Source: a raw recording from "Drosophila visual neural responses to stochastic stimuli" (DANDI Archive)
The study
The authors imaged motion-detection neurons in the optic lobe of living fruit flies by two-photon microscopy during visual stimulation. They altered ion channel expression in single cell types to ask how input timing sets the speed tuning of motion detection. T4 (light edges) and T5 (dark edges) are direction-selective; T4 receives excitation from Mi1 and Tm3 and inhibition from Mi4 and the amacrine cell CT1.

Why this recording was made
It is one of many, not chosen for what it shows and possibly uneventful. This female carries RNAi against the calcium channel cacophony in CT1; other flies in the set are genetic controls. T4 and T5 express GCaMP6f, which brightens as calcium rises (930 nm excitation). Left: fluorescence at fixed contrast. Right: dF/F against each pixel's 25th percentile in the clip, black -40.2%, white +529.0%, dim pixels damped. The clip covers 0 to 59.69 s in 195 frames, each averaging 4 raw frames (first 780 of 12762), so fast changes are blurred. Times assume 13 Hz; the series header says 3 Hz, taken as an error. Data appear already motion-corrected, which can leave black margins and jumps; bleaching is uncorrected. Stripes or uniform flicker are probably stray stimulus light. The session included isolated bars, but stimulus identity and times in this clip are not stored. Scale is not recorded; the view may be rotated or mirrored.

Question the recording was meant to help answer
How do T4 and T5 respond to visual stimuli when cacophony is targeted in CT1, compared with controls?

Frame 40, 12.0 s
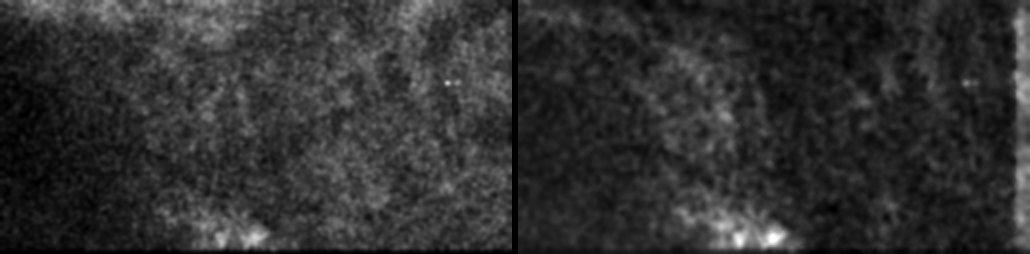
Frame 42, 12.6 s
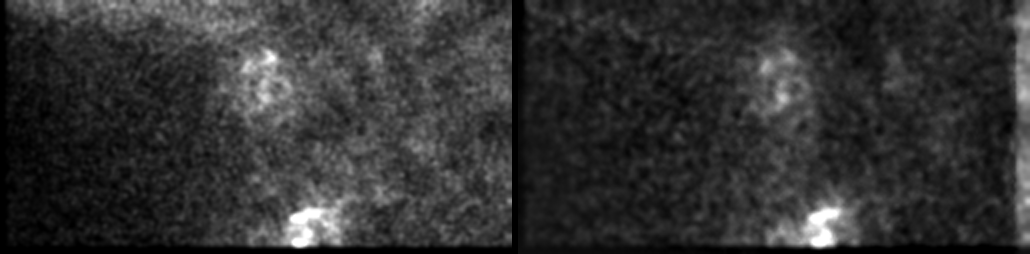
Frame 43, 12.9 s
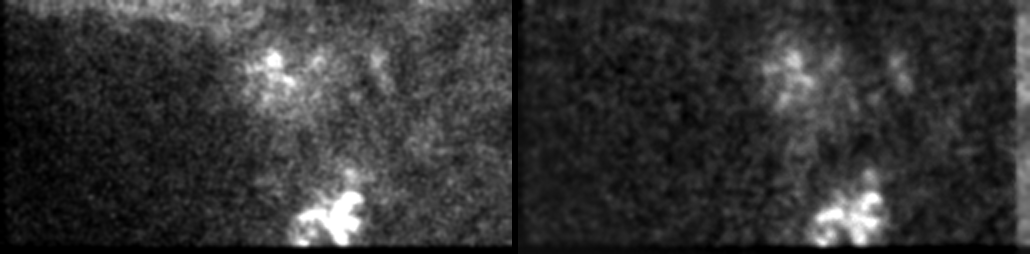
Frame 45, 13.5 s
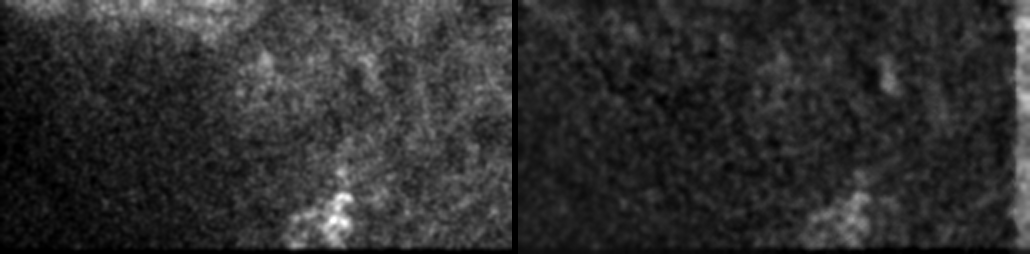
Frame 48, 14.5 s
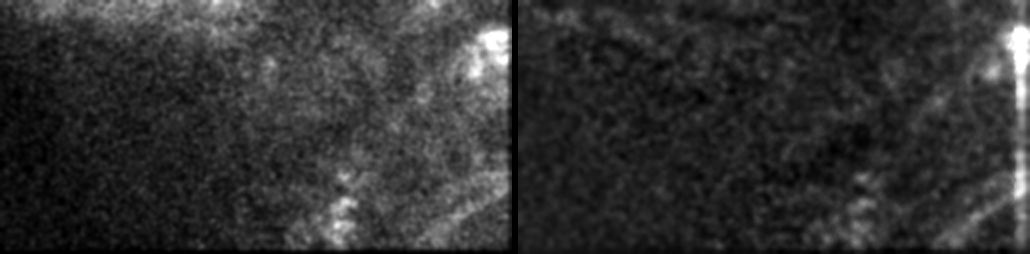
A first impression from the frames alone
Opposite travel directions may use complementary bands: outer bands for flank-to-centre waves, an intermediate band for centre-to-flank waves. Seen: in the two flank-to-centre waves (11.4-12.9 s and 23.7-25.2 s), activity lies mainly in two outer bands. One is along the tissue edge; the other is deeper, nearer the opposite border, and includes the flank patch at 11.7 s, the deep cluster at 12.6 s and the side-margin cluster at 14.5 and 25.5 s. In the centre-to-flank waves, the travelling part lies mainly between those bands: the lobes at 34.8 s, the speckled cluster at 35.1-35.7 s, the rounded side cluster at 45.8 s, the beaded central cluster near 46.5 s and the flank strands at 47.7 s. The screen glow suggests each direction was shown once with a light edge and once with a dark one, so the band seems to follow direction more than contrast. Established: T4/T5 axons are sorted by preferred direction into lobula plate layers. Inference: the bands could be such layers, so direction opponency would survive in this knockdown fly. Two outer bands sharing one direction are not explained by a simple layer stack; a dendritic neuropil or a different elevation could be involved. The notes call the fourth wave's pattern different but do not connect it to a direction rule.

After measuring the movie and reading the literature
Opposite motion directions light adjacent known layers
When an edge sweeps one way, the fly's motion cells light up in one strip of tissue, and when it sweeps back a neighbouring strip lights up. This fits the long-known direction layers of the fly brain and also appears in control flies.

T4 and T5 cells report edge motion, and their axons are sorted by preferred direction into lobula plate layers. The first reader proposed that left-to-right waves use two outer strips of tissue and right-to-left waves a strip between them, in a fly with cacophony knockdown in CT1.

What failed comes first. The upper of the two supposed outer strips does not follow direction in this movie. Direction maps made separately from bright and dark edges agree in the lower region (r=0.61) but not in the upper one (r=0.02). The upper region answered most strongly in a right-to-left epoch (86 units against 50 and 23 in the left-to-right waves), in a cluster that appeared almost at once. Layer identity, edge contrast and any knockdown effect cannot be tested without a z-stack, a stimulus log and repeats.

What is seen is a neighbouring pair. All four waves are real. Near the lower border, left-to-right responses lie a median 30-48 px below right-to-left ones in four of four opposite pairs, against -2 and +11 px for same-direction pairs. Those regions were chosen by hand, so a contrast-held-out test over the full depth was added: bright-edge and dark-edge direction maps agree in 5 of 5 testable movies, this one and four others (r=0.41-0.72, each above its shift null). A sixth movie shows the offset in its one usable contrast. Three of the six flies are controls.

Several measurements count against a tidy picture. In this movie the two right-to-left maps barely match (0.15) and a blind lag search found no consistent offset. In rec_15982237 one same-direction difference is as large as two opposite ones. Whole-window maps of opposite waves W1 and W3 match well (0.66). Contrast has a weaker spatial effect of its own in 4 of 5 movies. Upper patches have some direction structure in two controls (0.32, 0.45).

The processing is an unlikely source: residual shift is at most 0.4 px, and averaging raw frames blurs along the travel axis, not across strips. The fixed excerpt limits the data to one pass per direction and contrast.

The nearest work opened images T4/T5 terminals with ON and OFF edges and finds front-to-back and back-to-front layers (PMC8769539); a review states that adjacent layers carry opposite directions. Calling the strips layers 1 and 2 is inference. The source paper could not be opened. This is an ordinary sighting of known layers, joined to a third-band rule that was not supported.

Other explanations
1. Contrast (T4 versus T5) sorts the strips: about 0.05 as the main cause. Direction indices from the two contrasts agree in 5 of 5 testable movies (r=0.41-0.72). A contrast index also agrees across directions in 4 of 5 (0.23-0.46; -0.15 in rec_15982194), so contrast has some lesser spatial effect.
2. Elevation or dendritic retinotopy instead of layers: about 0.08; it would have to give the same order in all six flies.
3. Artefact: under 0.02. Residual shift is at most 0.4 px and saturation 0.025% of pixels. The lower strip lies near a border where up to about 7 px is lost. Averaging 4 raw frames blurs along the travel axis, about 40 px per frame, not across the strips.
4. True three-band rule: about 0.05. Upper region r=0.02 here and strong in W3.
5. Upper patches are layers 3/4, dendrites or responses to another stimulus part: undecided. For: the map of the non-travelling event at frames 28-35 resembles frames 187-195 (r=0.70) and W1 (0.60), but W3 too (0.43). Upper patches are direction-structured in some controls (r=0.32 in rec_15982194, 0.45 in rec_15983106, 0.13 in rec_15982437), so some direction signal there is not excluded.

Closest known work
Nearest: PMC8769539 (opened, passages). T4/T5 axon terminals imaged with GCaMP6f during ON and OFF edges; layers A and B average front-to-back and back-to-front, C and D up and down. Same: edge-evoked, layer-sorted opposite directions. Differs: known stimulus, many planes and flies, no CT1 knockdown. Left as new: only that the pair is visible in these CT1-cac RNAi clips, which is expected.
PMC5047565 (opened, passages): cardinal motion activates specific sublayers of the lobula plate; gratings instead of edges.
PMC7069908 (opened, passages): review; four T4/T5 subtypes project to four lobula plate layers, adjacent layers representing opposite directions.
PMC8371135 (opened, passages): CT1 carries ON information to T5; no layer map after cac RNAi in the passages read.
PMC6797552 (not opened, listed): second optic chiasm inverts the anteroposterior axis.

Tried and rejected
Whole-window maximum maps: opposite W1 and W3 correlate at 0.66, more than W1-W2 (0.55) or W3-W4 (0.39) in this movie; likewise 0.75 in rec_15982437. Non-travelling clusters dominate such maps, so travel-locked maps were used; even these leave W1-W3 at 0.56 in rec_15982437.
Linear peak fits were unreliable for W2 and W4 (r=0.33, -0.60) and were refitted by ridge search.
In rec_15983430 the ridge failed for W2 (wrong sign, score 0.52) and W4 (0.64); both dropped.
Lower regions for the centroid test were hand-chosen after seeing the maps, so a whole-depth test was added. It passed as a contrast-held-out index in 5 of 5 movies; as a lag search it passed in the 4 other testable movies but failed in the main one. The shift null treats smoothed maps, so its p values (0.002-0.004) are rough.

